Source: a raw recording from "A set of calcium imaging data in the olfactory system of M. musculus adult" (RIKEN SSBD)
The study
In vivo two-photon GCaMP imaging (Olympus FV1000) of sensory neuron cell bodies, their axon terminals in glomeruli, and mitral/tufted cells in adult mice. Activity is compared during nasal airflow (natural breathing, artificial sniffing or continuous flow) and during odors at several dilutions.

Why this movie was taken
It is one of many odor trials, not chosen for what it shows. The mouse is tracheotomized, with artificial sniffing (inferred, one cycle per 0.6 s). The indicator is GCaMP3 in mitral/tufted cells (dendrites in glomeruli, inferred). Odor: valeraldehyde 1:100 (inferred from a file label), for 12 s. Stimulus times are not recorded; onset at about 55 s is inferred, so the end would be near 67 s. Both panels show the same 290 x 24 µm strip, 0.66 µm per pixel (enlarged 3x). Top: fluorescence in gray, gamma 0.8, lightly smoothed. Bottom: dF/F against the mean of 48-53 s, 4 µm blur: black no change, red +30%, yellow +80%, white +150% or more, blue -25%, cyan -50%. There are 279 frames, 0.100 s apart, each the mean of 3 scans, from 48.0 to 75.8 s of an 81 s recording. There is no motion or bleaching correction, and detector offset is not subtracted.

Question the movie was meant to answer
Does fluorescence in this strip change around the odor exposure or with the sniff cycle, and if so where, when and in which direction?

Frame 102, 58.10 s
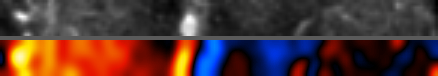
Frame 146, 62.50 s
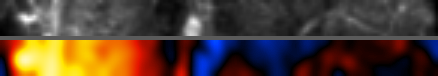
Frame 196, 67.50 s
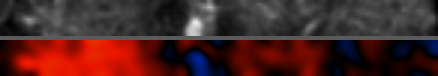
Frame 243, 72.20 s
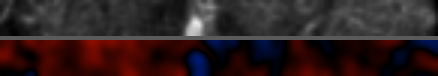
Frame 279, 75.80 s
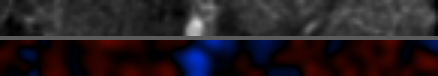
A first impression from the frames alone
After odor end the same territory is driven at a different sniff phase, nearly opposite to the central rhythm. Seen and measured in the notes: odor-driven peaks keep a 0.6 s schedule until 66.8-66.9 s, the next expected peak near 67.5 s is missing, then smaller rises come at 67.8, 68.4 and 69.0 s, about 0.4 s late, while the central neuropil keeps its own pre-odor schedule. The notes report the same timing in all four trials. Slow calcium decay cannot create new late peaks. Inference: inhaled odor and a second drive reach this territory at different phases; candidates are exhalation or pressure-driven input, odor desorbing late from mucosa or tubing, or rebound from inhibition timed by the neighbouring glomerulus. The antiphase to the centre fits the last idea, but the movie cannot choose.

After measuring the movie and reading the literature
After odor stops, one glomerulus changes sniff timing
When a 12-second odor ends, a strongly excited patch of one mouse's olfactory bulb keeps pulsing weakly with each artificial sniff for about 8 seconds, but at a different point in the sniff cycle, close to opposite to its neighbour, in all four trials examined; the cause is not known.

The cause of this effect could not be tested: there is no nasal pressure, odor concentration, clean-air blank or sensory-axon movie among those offered. What follows separates what is seen from what is inferred.

Seen. Each artificial sniff moves air through the nose, and two neighbouring territories of mitral/tufted dendrites (identity inferred) follow it differently. The central neuropil pulses before odor, is suppressed during it, and pulses afterwards on the same clock. The left territory is nearly silent before odor (1.3-2.4% ripple), pulses by 33-43% during odor, then decays while still pulsing. In that decay its timing changes. It leads the centre by 0.15-0.17 s during odor and by 0.24-0.28 s at 69.4-75.4 s. Individual cycles lie near antiphase in 47 of 52 after odor, against 7 of 56 during and 5 of 44 before; the change is significant in 4 of 4 trials. Sniff clocks differ between trials but the lag does not. Motion, a clock jump, detrending, region choice and crosstalk do not explain it. Averaging three scans per frame affects both territories and all periods alike.

The claim covers one field, one odor and one pair of territories. The first reader's 'about 0.4 s late' is only one reading: on a 0.6 s cycle it is equally an advance of 0.10-0.18 s. A wholly missing peak is clear in the main movie; the other three show small transition peaks.

Inferred. Something other than freshly inhaled odor sets the later timing. That the neighbour does so is not supported: ripple size does not follow the neighbour's amplitude (partial r = 0.01, a weak test) and has no gradient toward it. Ripple does follow residual calcium (r = 0.72), which fits airflow-linked suppression of still-active dendrites, my first choice at only about 35%. Against it, in one trial the mean had returned to 0.4% while a 4.7% ripple remained, twice the pre-odor level. Leftover odor, possibly carried on outflow, is nearly as likely (about 30%), and a separate airflow-driven excitation unmasked by odor is possible (about 20%).

The nearest paper opened, PMC6597857, reports both post-odor transients blamed on residual odor and inhalation-linked suppression visible only on a raised baseline. It does not compare sniff phase across odor offset. The probable source, Iwata et al. 2017, could not be opened; as described in PMC12506969 it reports odor shifting the phase of an airflow rhythm. What is left as new is the stable near-antiphase timing after odor. Blanks, recorded pressure and odor, and sensory-axon imaging of the same glomerulus would decide between the causes.

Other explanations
(1) Residual odor in nose or tubing, inhaled weakly or blown back on outflow, about 30%. For: slow decay after offset; PMC6597857 assigns small post-odor transients to incomplete clearance; ripple follows the residual signal. Against: weaker odor should arrive later, whereas the smallest change is an advance; a delay of about 0.45 s looks too long. Outflow-driven input remains possible and untested.
(2) Excitatory airflow drive with its own phase in this glomerulus, unmasked or potentiated by odor, about 20%. For: glomerulus-specific airflow phase and odor-induced phase shifts, reported by Iwata 2017 as described in PMC12506969; ripple outlasts the raised mean. Against: pre-odor A has only 1.3-2.4% ripple at another lag (-0.10 to -0.16 s), though near the floor and possibly mixed with out-of-focus light.
(3) Inhibition or rebound timed by the central glomerulus, about 10%. For: antiphase; C above its baseline after offset. Against: cycle-by-cycle partial correlation with C amplitude r = 0.01 (52 cycles; weak test) and no gradient toward C; PMC8059884 found little evidence for lateral suppression.
(4) Artefact, about 3%. Motion 0.05 um or less; sniff-clock jump excluded by C; crosstalk excluded because C was as strong before odor (10-14%) without antiphase in A; not detrending.
The remainder is other causes.

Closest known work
Nearest opened paper: PMC6597857 (passages). Same: artificial inhalation with mitral/tufted GCaMP; small transients just after odor attributed to residual odor; inhalation-linked suppression visible only on a raised baseline. Differs: 0.25 Hz inhalation, no sniff-phase comparison across odor offset. Left as new: the stable, near-antiphase sniff timing of one territory for about 8 s after odor, against a neighbour that keeps its phase.
PMC12506969 (passages): describes Iwata 2017's odor-induced phase shifts; differs: odor versus airflow, not after odor.
PMC7378796 (passages): sniff-locking of sensory axons and mitral/tufted cells; no post-odor phase in passages read.
PMC8059884 (passages): suppression mostly inherited from glutamate input; bears on rival 3.
PMC3578271 (passages): juxtaglomerular OFF responses; a transient, not a phase change.
PMC3626767 (passages): reverse-flow odor is weaker and slower; steady flow, no phase.
PMC3027679 (passages): flow rate changes responses; no offset phase.
PMC6596515: not open. Iwata 2017: not opened.

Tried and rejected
Rejected: motion; sniff-clock jump at offset; detrending or decay artefact; choice of region; crosstalk from C; simple return to the pre-odor phase (permutation p = 0.0002 in 4 of 4; subtracting the pre-odor vector moves the lag nearer to 0.30: 0.28-0.30 s).
Raw-data handling: frames are means of 3 scans at 0.1 s, six per sniff, lightly smoothed and cropped to a strip. Averaging can blur timing by up to about 0.1 s but equally in A and C and in all epochs, so it cannot create a change between epochs. Undoing gamma on 8-bit data and the unsubtracted offset affect sizes, not phase. Out-of-focus C-phase light would pull A toward C, not away. The excerpt ends at 75.8 s, so the end of the effect is not seen. A single optical plane cannot separate overlapping cells.
Measurements against my reading: ripple persists when the mean has nearly recovered; 67.6-69.4 s alone is not significant; columns 155-170 and the bright left spot (20-35) do not show clean antiphase; small transition peaks near 67.1-67.4 s in three trials; the right territory has almost no post-odor ripple.
A check was an empty run; a check stopped on an indexing error, rerun as a check.

